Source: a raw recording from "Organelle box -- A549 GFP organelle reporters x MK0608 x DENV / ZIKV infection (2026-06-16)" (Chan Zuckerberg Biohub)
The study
Live A549 human lung adenocarcinoma cells, each well carrying one GFP organelle marker and one mCherry virus reporter, are filmed with or without dengue or Zika virus, in MK-0608 (inhibitor of viral genome replication) or DMSO vehicle.

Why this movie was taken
It is one of 16 fields from well D6 (Zika virus plus MK-0608, 30 µM), in a collection comparing infection and drug; companion wells are A6 (uninfected, DMSO), B6 (uninfected, MK-0608) and C6 (Zika, DMSO). Top left: GFP-G3BP1, a stress-granule marker (maximum projection, perhaps not full cell depth). Top right: label-free phase, one plane. Bottom left: mCherry pAL17, a ZIKV translocation sensor; from general knowledge, such sensors are ER-anchored and enter the nucleus when cut by the viral protease. Bottom right: merge, GFP green, mCherry magenta. Four frames at 0, 6, 12 and 18 h after the first; filming began a few hours after virus addition, dose not given. Spinning disk, 0.353 µm per pixel, gamma 0.7, fixed contrast; bright parts can saturate. No bleaching, drift or focus correction. Cells may move, divide or detach unseen between frames; fields may overlap.

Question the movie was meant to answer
In virus-exposed, drug-treated cells, do the distributions of G3BP1 and the sensor change over 18 h, in which cells, and how do they compare with the companion wells?

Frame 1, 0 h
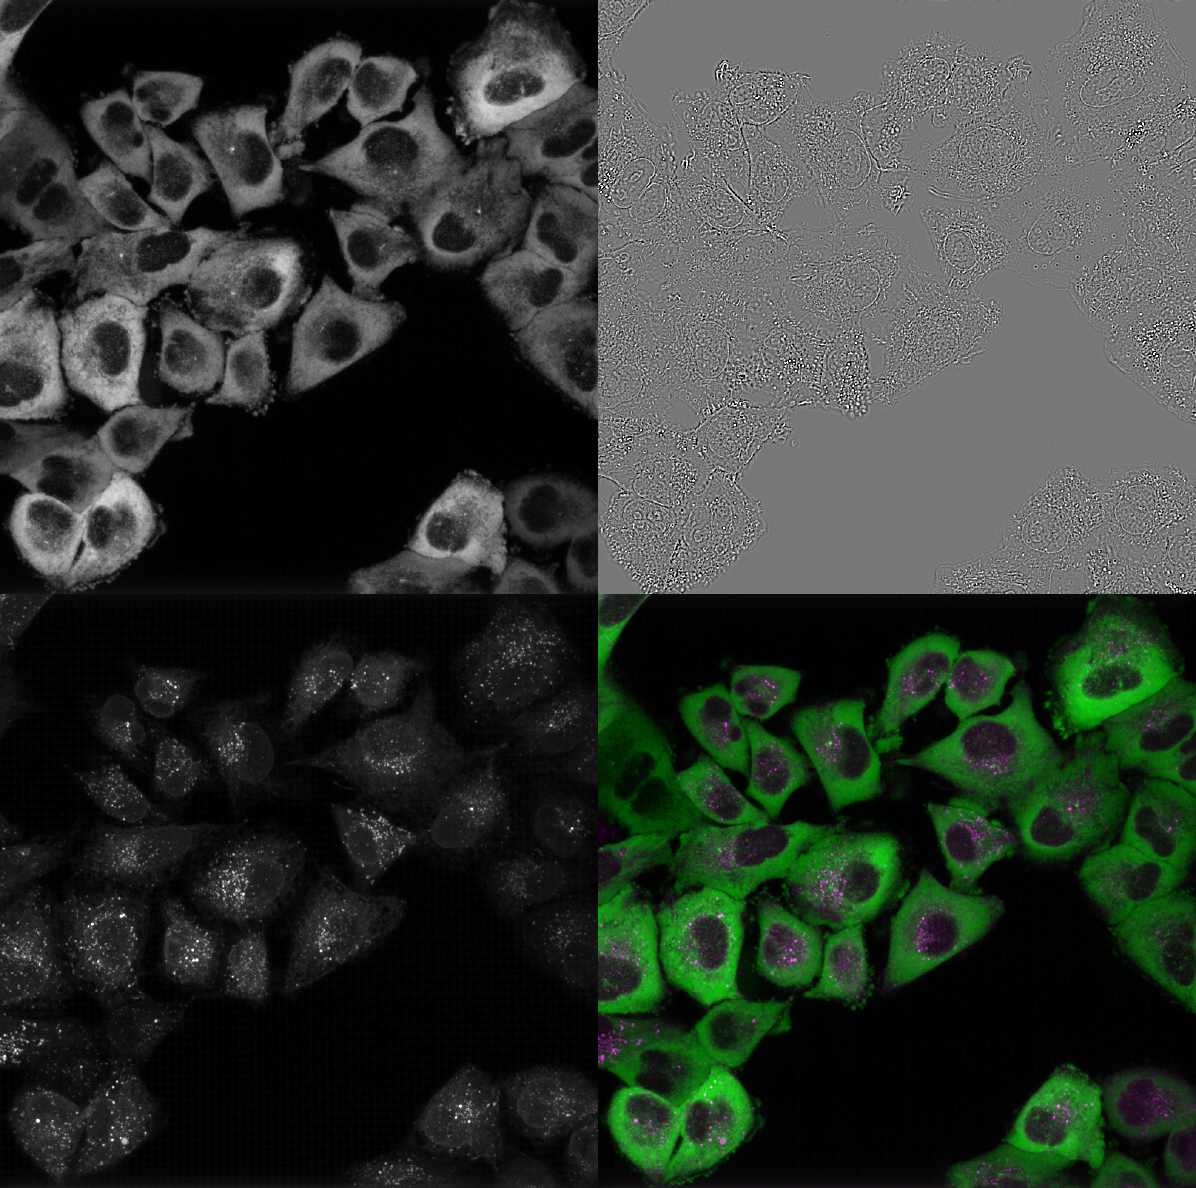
These A549 cells carry two reporters that test how far Zika infection gets when genome copying is blocked. G3BP1 is an RNA-binding protein that is normally spread through the cytosol; when translation initiation stalls, it condenses with mRNA into stress granules. The pAL17 sensor should stay on ER membranes until the viral NS2B-NS3 protease cuts it and frees mCherry to enter the nucleus. MK-0608, a nucleoside analogue, acts on the viral polymerase, so incoming genomes could still be translated but should not multiply, leaving little protease.

At this point the cells look unstressed. G3BP1 fills the cytoplasm and is largely excluded from nuclei, at levels that differ between cells, probably because of expression. A few cells hold one or a few small G3BP1 spots, but none shows a field of granules. The sensor sits in puncta clustered beside nuclei, over a faint cytoplasmic haze and some nuclear rims, as expected for a membrane-bound pool. The puncta may be lysosomes, where mCherry resists degradation. Some nuclei carry weak signal, but none clearly outshines its cytoplasm, so cleavage is not evident.

This does not show which cells are infected: it is early, and in other work Zika suppresses stress granules. Drug effect can be judged only against C6, and baseline against A6 and B6.

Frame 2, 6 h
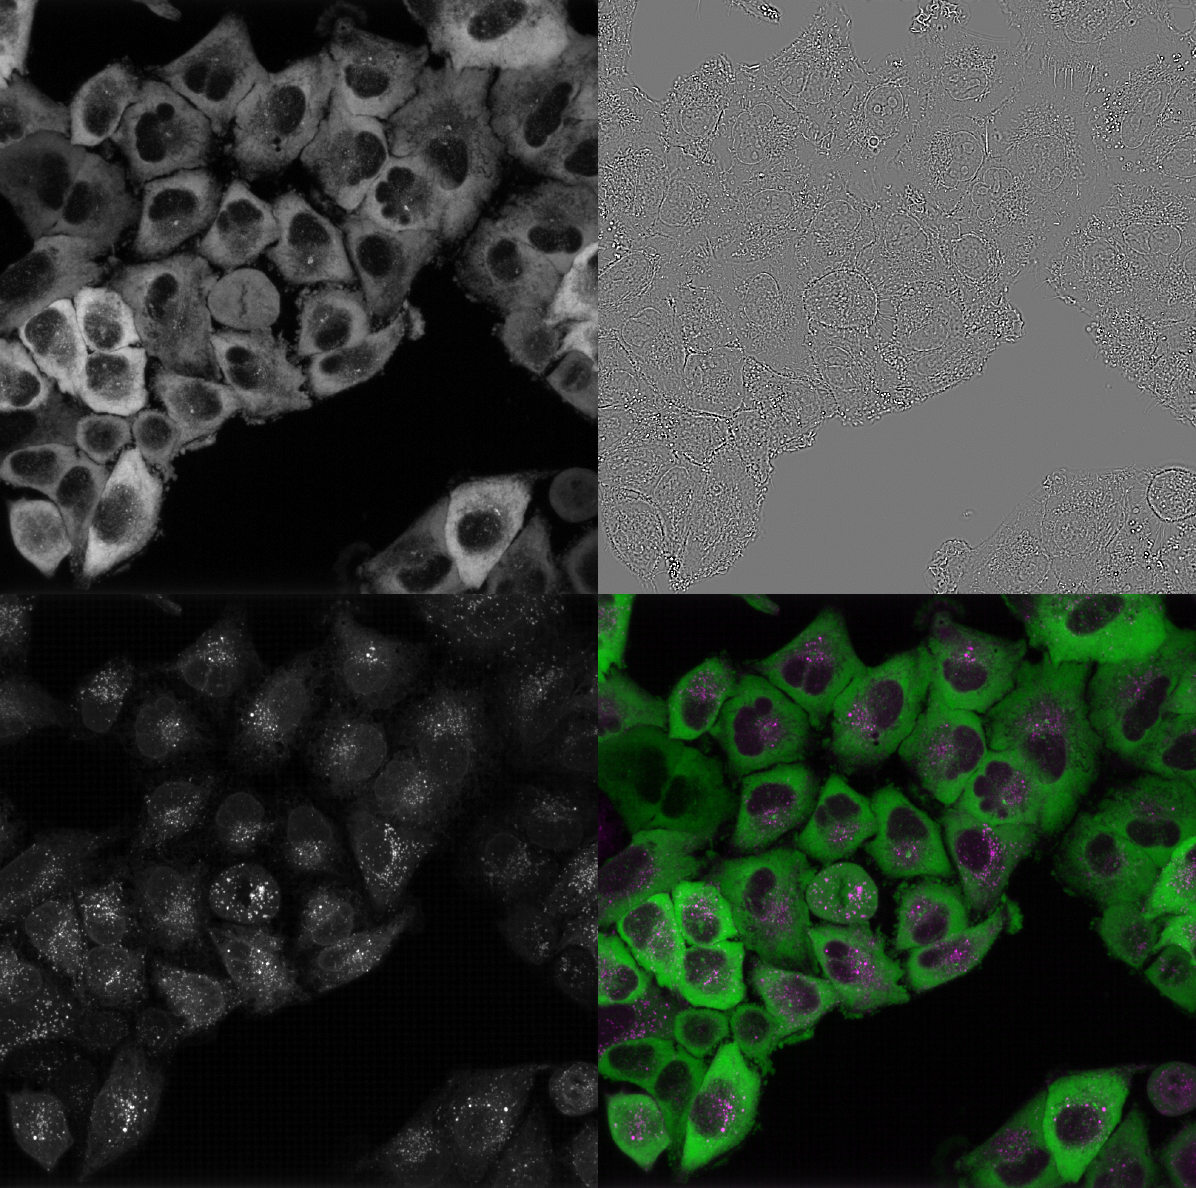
The cells are still cycling and moving, and neither reporter shows a clear viral response. One cell has rounded into mitosis: G3BP1 now fills it except for a narrow central bar, probably the metaphase plate, because the nuclear envelope no longer holds G3BP1 out. Its sensor puncta look brighter, perhaps because rounding stacks more of them into the projection. A second rounded cell may also be dividing. The island is fuller, consistent with division plus migration, but six-hour gaps prevent tracing lineages.

In interphase cells, G3BP1 stays diffuse, with only isolated juxtanuclear spots in some cells, so there is no widespread stress-granule response. The same isolated spots occur in uninfected wells. The sensor remains in perinuclear puncta, without convincing nuclear filling. That fits low protease activity, but at this time it cannot separate drug action from too early a stage: the drug-free Zika well C6 also still lacks granule fields and strong nuclear filling.

Several nuclei are strongly lobed. Similar lobed and petal-shaped nuclei are already common in the uninfected wells, with or without MK-0608 (A6 and B6), so neither virus nor drug is needed to produce them; division errors and A549 variability are the likelier sources.

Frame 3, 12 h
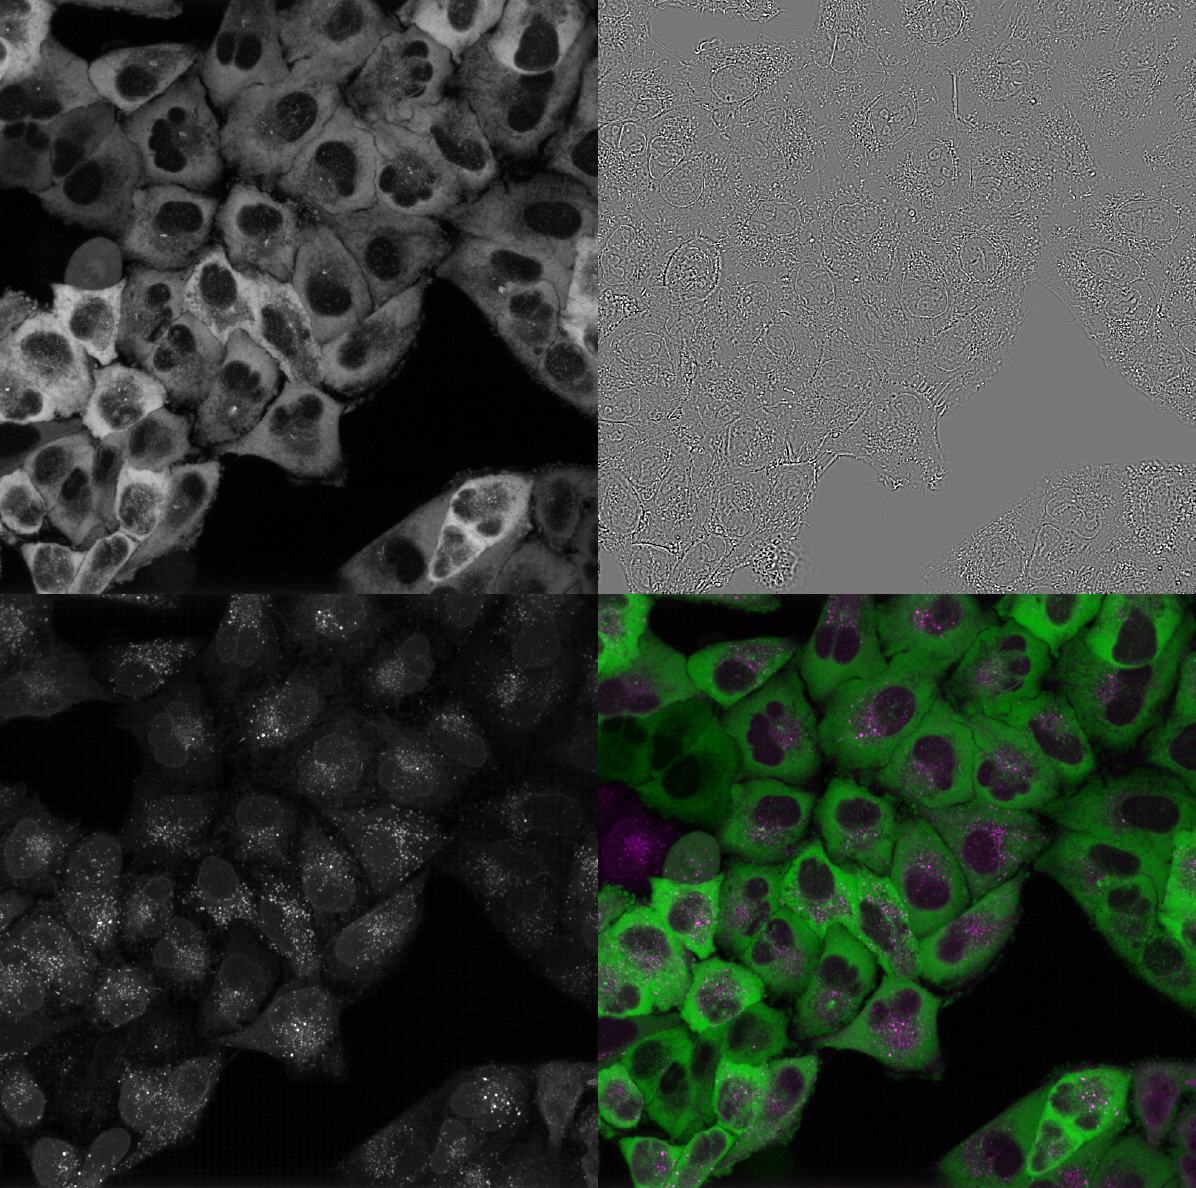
The cells kept dividing and spreading, with little sign that virus has reshaped either reporter. The metaphase-like cell and the second rounded cell have gone from their positions, and a newly rounded cell has even G3BP1 with no dark nucleus, so it is probably in mitosis. The lone G3BP1-bright cell in the neighbouring island has given way to two adjoining bright cells, most simply explained by a division, although it was not caught. One has several nuclear lobes, as do many uninfected A549 cells here. The islands now nearly touch, through migration as well as growth.

G3BP1 remains diffuse, with only isolated juxtanuclear spots. Sensor puncta persist, while several nuclei form faint discs slightly above the nearby haze. Nuclear sensor is typically about equal to that in the surrounding cytoplasm, close to the uninfected wells A6 and B6, so these discs are mostly background, though slight cleavage in some cells is possible. The drug-free Zika well C6 is already different at this time: many nuclei there are brightly filled and many cells carry fields of G3BP1 foci. MK-0608 has therefore probably held infection back, keeping both viral protease and the trigger for G3BP1 condensation low. One cell has sensor but almost no G3BP1, and a few have the reverse, so cells lacking sensor cannot report protease.

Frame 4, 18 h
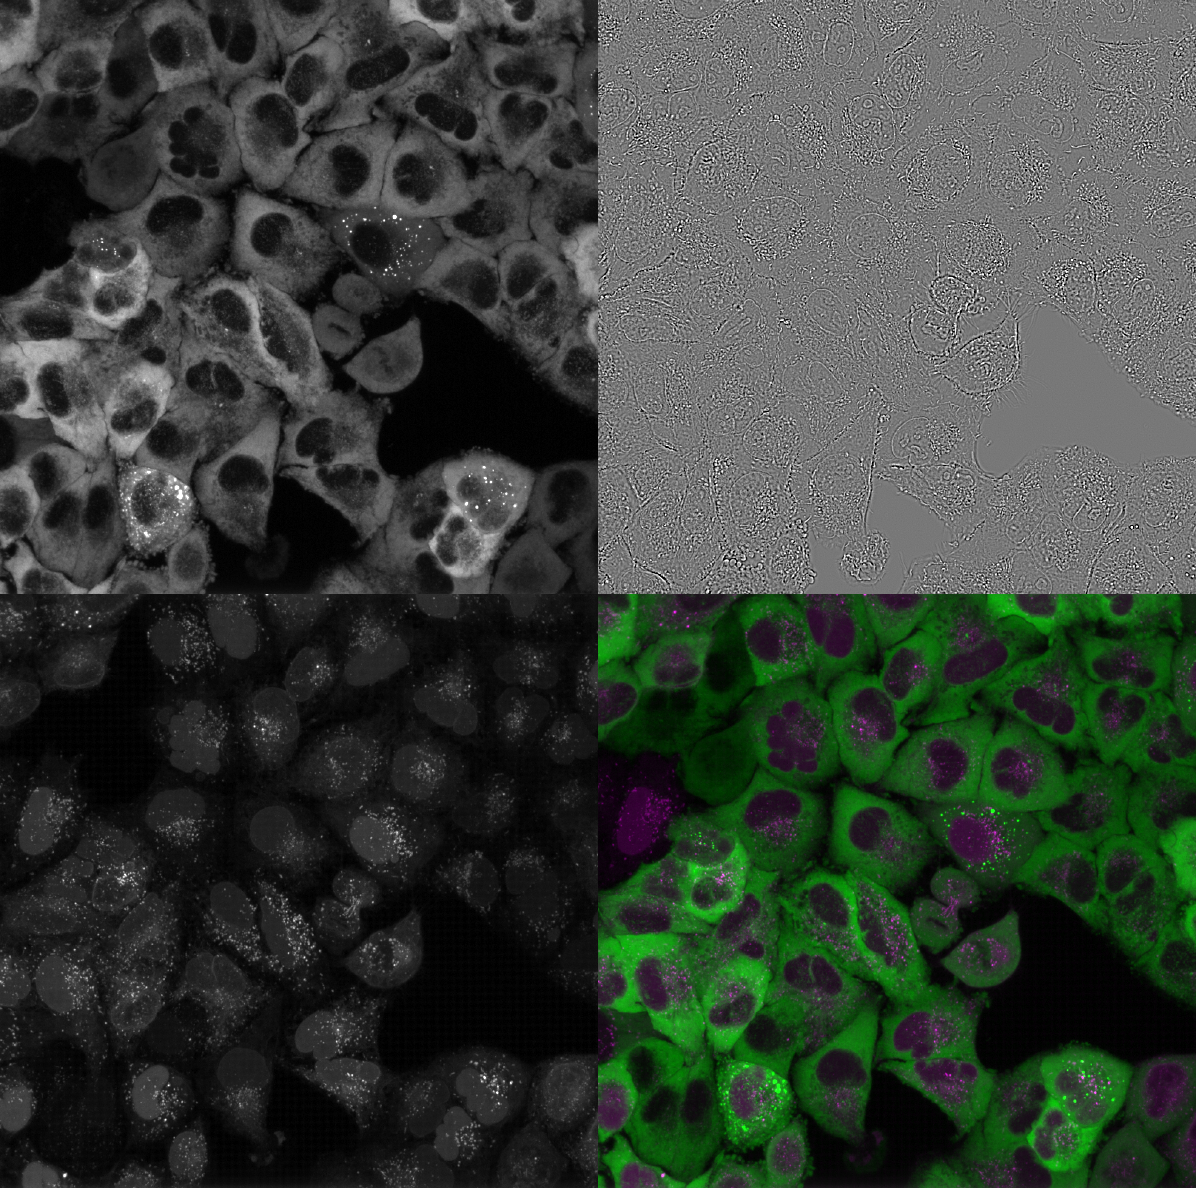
Both reporters now respond, and the pattern points to Zika infection breaking through the drug. G3BP1 has condensed in a small minority of cells: one beside the dividing cells is full of compact dots, a rounder cell below has dense, coarse ones, one of the bright adjoining pair has scattered foci while its partner has few if any, another has a small cluster, and a cell cut by the field edge shows a few. The first can be followed from earlier frames. Its G3BP1 was already somewhat low, and its cytosol fell further relative to its neighbours as dots formed, so low expression and recruitment into foci both contribute. The foci may be stress granules, but in A549 cells RNase L activation also makes small G3BP1-positive bodies (PMC7008361).

The sensor has shifted more widely: many nuclei now stand out as filled discs, including those of the first two foci-bearing cells, while puncta persist. Typical nuclear signal has risen from about equal to the nearby cytoplasm to about twice it. Neither uninfected well does this over the same 18 h, with or without MK-0608, which argues against slow build-up of free mCherry or drug stress and makes viral cleavage the best reading. In C6 both changes were under way six hours earlier, and they are still more extensive now. The drug thus appears to delay and weaken infection without abolishing it, so the protease could come from incoming genomes, residual replication or both. Filled nuclei without foci outnumber those with them, so cleavage probably precedes or needs less viral product than the G3BP1 response; sensing of viral double-stranded RNA is a likely trigger.

Division continues, with a metaphase-like cell beside a probable late-mitotic pair.

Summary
GFP-G3BP1 reports stress granules and related RNA condensates. The pAL17 sensor should stay on ER membranes until Zika protease frees mCherry to enter nuclei. MK-0608 should block genome copying but not translation of incoming genomes, so any protease should be scarce.

At 0 h the cells kept G3BP1 diffuse in the cytoplasm and sensor mainly in perinuclear puncta. At 6 and 12 h they looked much the same: isolated juxtanuclear G3BP1 spots but no fields of foci, and some nuclei faintly above the sensor haze. Mitotic or probable mitotic cells at 6, 12 and 18 h, with spreading islands, show that proliferation continued. By 18 h about four cells, plus one at the field edge, held G3BP1 foci, while many more had sensor-filled nuclei. Uninfected wells show neither change, and drug-free Zika cells show both earlier and more strongly. The best reading is infection delayed and weakened by MK-0608, not abolished.

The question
Yes, both distributions change, clearly only between 12 and 18 h. G3BP1 condenses in few cells: one beside the dividing cells, a rounder cell below, one of the bright adjoining pair, one with a small cluster, and one cut by the edge. Nuclear filling by the sensor is much wider, including the first two foci-bearing cells and many without foci. Typical nuclear sensor goes from about equal to the nearby cytoplasm (1.0–1.3 at 0–12 h) to about twice it at 18 h; another D6 field does the same and also gains a minority of foci-bearing cells. In the A6 and B6 fields the ratio stays near or below 1 at 18 h (about 0.9), with no granule fields. In two C6 fields many nuclei are filled (1.4–2.1) and many cells carry foci by 12 h, with filling stronger at 18 h (1.7–3.8). D6 at 18 h thus resembles a milder C6 at 12 h, a lag of roughly six hours. The ratios are approximate, each condition is one well, and its fields are not independent. Infection itself is not labelled, so which cells are infected is inferred from the sensor.

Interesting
1. G3BP1 condensation needs more than abundant G3BP1. Bright cells lacked foci through 12 h, and at 18 h some still do, while a dim cell is full of them. Because C6 is rich in foci and B6 is not, virus, not drug, is the likely trigger; fairly confident. Whether these are PKR-driven stress granules or RNase L-dependent bodies is open: adenovirus work in A549 cites RNase L-type bodies in Zika infection and shows cycloheximide blocks stress granules but not those bodies (PMC13426940). Test with cycloheximide, PKR and RNase L knockouts, and viral RNA staining.

2. Sensor cleavage runs ahead of G3BP1 condensation: filled nuclei far outnumber foci-bearing cells here. A cell with sensor but almost no G3BP1 reporter, probably the same one at 12 and 18 h, has a strongly labelled nucleus at both times, so the signal needs neither visible GFP-G3BP1 nor GFP bleed-through. Escape at 30 µM is plausible: the same nucleoside's published Zika EC50 in Vero cells is about 1–20 µM depending on the assay (PMC4862633), and A549 may differ. Test a protease-resistant sensor, an NS2B-NS3 inhibitor and a dose series.

3. Strongly lobed nuclei, some petal-like, including a probable persisting example at 12 and 18 h, are not a sign of infection or drug: A6 and B6 have them from the start. They may reflect failed chromosome segregation or A549 variability. Whether their frequency differs needs counts in all four wells, with histone-labelled imaging every few minutes.

